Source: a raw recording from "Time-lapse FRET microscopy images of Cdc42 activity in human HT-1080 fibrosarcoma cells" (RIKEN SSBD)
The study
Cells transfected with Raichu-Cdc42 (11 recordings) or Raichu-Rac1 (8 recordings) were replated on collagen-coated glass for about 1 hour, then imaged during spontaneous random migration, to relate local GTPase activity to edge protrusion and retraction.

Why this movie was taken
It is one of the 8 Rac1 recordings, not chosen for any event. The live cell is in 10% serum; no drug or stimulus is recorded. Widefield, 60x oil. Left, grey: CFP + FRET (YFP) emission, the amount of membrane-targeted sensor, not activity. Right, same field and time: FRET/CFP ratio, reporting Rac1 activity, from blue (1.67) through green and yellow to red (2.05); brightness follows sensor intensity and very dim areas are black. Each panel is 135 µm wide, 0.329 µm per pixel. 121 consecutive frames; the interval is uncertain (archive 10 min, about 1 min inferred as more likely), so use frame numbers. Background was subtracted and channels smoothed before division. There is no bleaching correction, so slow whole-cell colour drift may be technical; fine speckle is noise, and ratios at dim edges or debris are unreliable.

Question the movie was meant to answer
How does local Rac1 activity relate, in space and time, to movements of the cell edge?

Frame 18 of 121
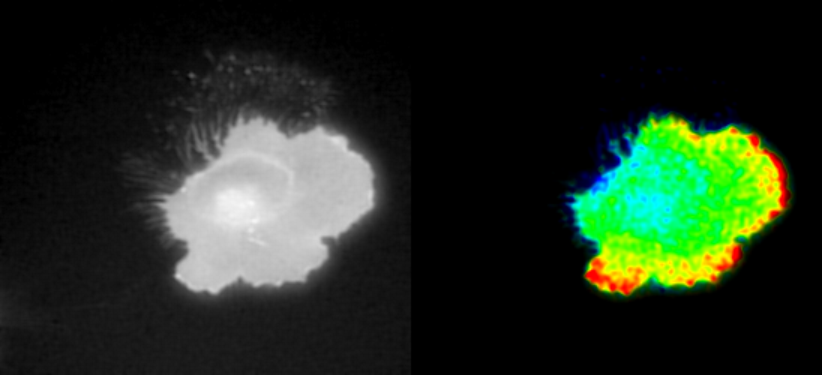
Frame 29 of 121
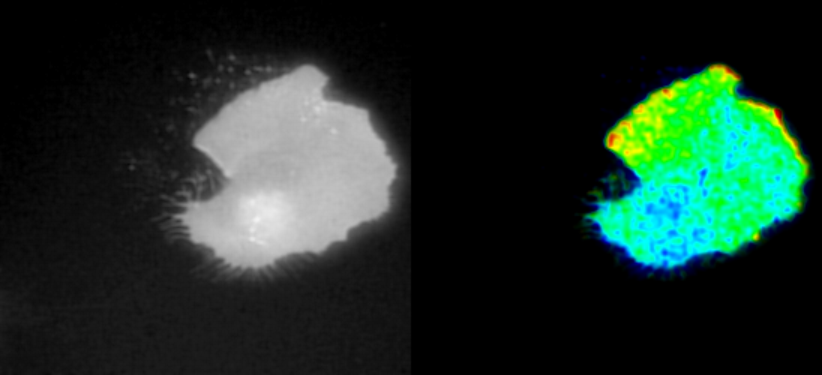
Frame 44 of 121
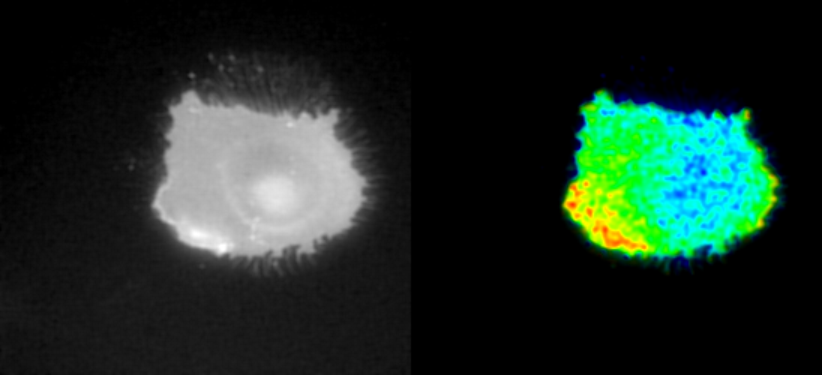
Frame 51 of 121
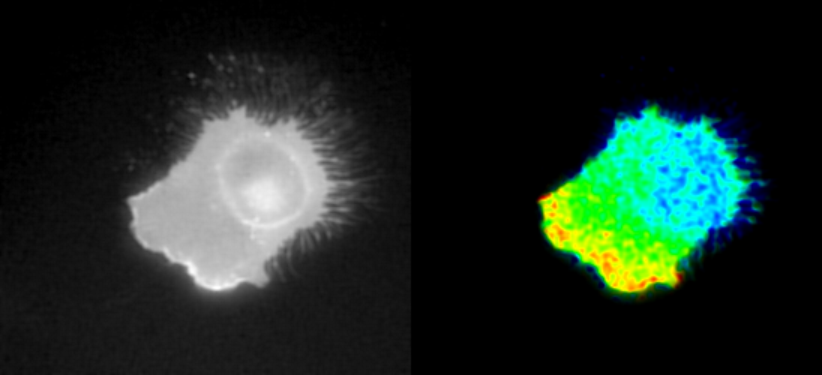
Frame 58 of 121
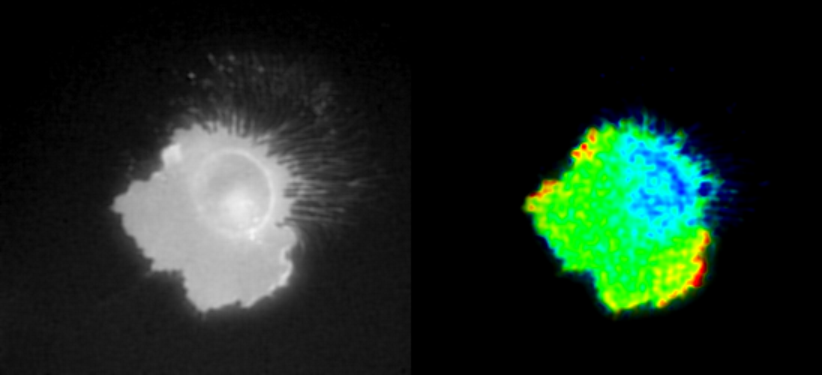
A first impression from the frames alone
The Rac1-active front travels almost a full circuit around the cell in one rotational sense, and part of the route is repeated. Seen: the dominant active edge lies on the right and lower right (14-21), the upper right and upper margin (25-35), the left (38-42), the lower left (44-49), the lower margin (51-52), the lower right (55-62) and the right again (62-66). This is a counter-clockwise circuit in the image. The upper nub then feeds the left margin (66-79), and activity concentrates at the lower left (83-93), which repeats part of the route in the same sense. The notes describe single handovers, not this continuous sequence. Established knowledge: lateral actin/Rac waves and cell chirality are known in other systems. Inference: local positive feedback with a refractory zone behind it could carry a front sideways. Against it: the upper-left flank relights out of sequence (52-58), activity jumps back up the left margin (97-103), and this is one cell.

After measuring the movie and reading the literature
A Rac1-active protruding front circles one cell
In one of four crawling cancer cells examined, the stretch of edge that pushes outward with high Rac1 activity slid almost once around the cell in 56 frames before dying out, and whether its one-way direction was more than chance could not be shown.

Two claims in the first reading did not survive, and they come first. A preferred rotational sense is not shown: random fields with the same space-time spectrum and no left-right preference match the track in 4.7% (ratio) and 8.7% (velocity) of draws and usually contain some near-circuit (77-98%). And there is no second lap: after frame 66 the pattern is stationary or slips slightly backwards.

What remains is clear in this one cell, 1 of 4 measured. From frame 10 to 66 a band of high Rac1 ratio moves from the right edge over the top, down the left, along the bottom and back to the right, 345 degrees at about 7 degrees per frame. Edge velocity, from the intensity panel alone, follows the same path over 355 degrees. The path survives other origins, arc-length coordinates, rim depths and removal of all smoothing; every frame was used, so neither excerpting nor averaging made it. None of 120 random fields with the same spatial and temporal correlation, but no link between them, reached it in either readout. The stricter directed-shift statistic gives p 0.010 for velocity but only 0.070 for the ratio.

At about frame 50 the front appears to split, one branch going on to the right edge, the other climbing the left flank. This accounts for most of the relighting that the first reader found out of sequence, although part may be fresh ignition. The perinuclear body swings about half a turn and then returns, and the retraction zone keeps no fixed distance from the front, so the cell does not turn as a unit.

Repetition is weak. Cell07 runs clockwise and then counter-clockwise with borderline support; cell04 is mixed; cell02 shows none. Handedness is not needed to explain the data.

Cause is untested. Edge motion leads the Rac1 ratio by one to two frames in 4 of 4 cells, as the source group reported, so Rac1 may follow the edge. Feedback with a recovering zone behind it is inference.

The nearest paper, PMC4669460, opened in part, already reports laterally propagating, wave-like protrusion in these cells and its speed. New here is only the near-complete circuit of one followed front and its apparent splitting. The decisive next step is to score circuits, splits and reversals in all 19 recordings with fixed rules, and to perturb the front optically.

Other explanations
1. Chance order of patches that do not travel: rejected in main (0 of 120; 0 of 100); not rejected in cell02, mixed in cell04. For main about 7%.

2. Lateral spreading either way, one-way run by chance: not excluded and favoured for direction. Symmetric fields match in 4.7-8.7%, near-circuits in 77-98%; the front in main appears to split both ways and cell07 runs both ways. About 70%.

3. Intrinsic chirality: main counter-clockwise, cell07 both, cell04 clockwise by phase (-650 deg in 50 frames) though its shift test is null. Too few cells to exclude; below 5%.

4. Artefact of excerpting, projection or smoothing: stills could not create it, since all 121 frames were measured; it survives no smoothing, other origins, arc length and rim depths. The angular projection exaggerates concave shapes. Widefield adds cell thickness to the ratio but not to the edge-velocity path. Bleaching or drift (hue index 0.55 to 0.29) is removed by the frame mean. Below 3%.

5. Mechanical origin, with Rac1 following the edge: fits the motion-before-Rac1 lag and the half-turn body swing, but the body does not complete the turn. Not separable here; about 30% as driver.

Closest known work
Nearest, opened in part: PMC4669460. Same: cell type, sensors, probably the same data, lateral wave-like protrusion and its speed. Left as new: one followed front making nearly a full circuit, and an apparent split.

PMC2573959 (opened in part): same group, HT1080 Rac1 position-time maps, motion before Rac1; no circling in passages read.

PMC6432713 (opened in part): Ras/PIP3 waves along the Dictyostelium periphery in latrunculin plus caffeine; same geometry, different organism and molecule, no actin-driven protrusion.

PMC7929972 (opened in part): GTPase/F-actin models with waves and spirals in moving cells; theory.

PMC7380942 (opened, searched for lateral/perimeter words, no match): front-rear Rac/Rho waves, from abstract.

PMC3305346 (opened, searched for rotation words, no match): curvature waves along Dictyostelium sides, from abstract.

PMC6413885: abstract only; protrusion regulators as cortical waves.

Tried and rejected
First-harmonic phase and spectral handedness: not significant in any cell for asymmetry (p 0.14-0.87); the joint rotation-and-R2 test was p 0.046 and 0.016 (main ratio), 0.419 and 0.266 (main velocity), 0.002-0.007 (cell04), but cell04 then failed the directed-shift test, so its clockwise drift is not used as a repeat. Counting near-circuits: main 1 and 1, cell02 0 and 2, cell07 3 and 4, cell04 2 and 3 (ratio and velocity); none exceeds symmetric surrogates. Longest velocity ridge over all frames (+625 deg) passes through negative values; not used. My earlier statements that the nucleus and retraction zone turn in step with the front are withdrawn. Cell04 failed once on panel width, rerun. Cdc42 movie not available.

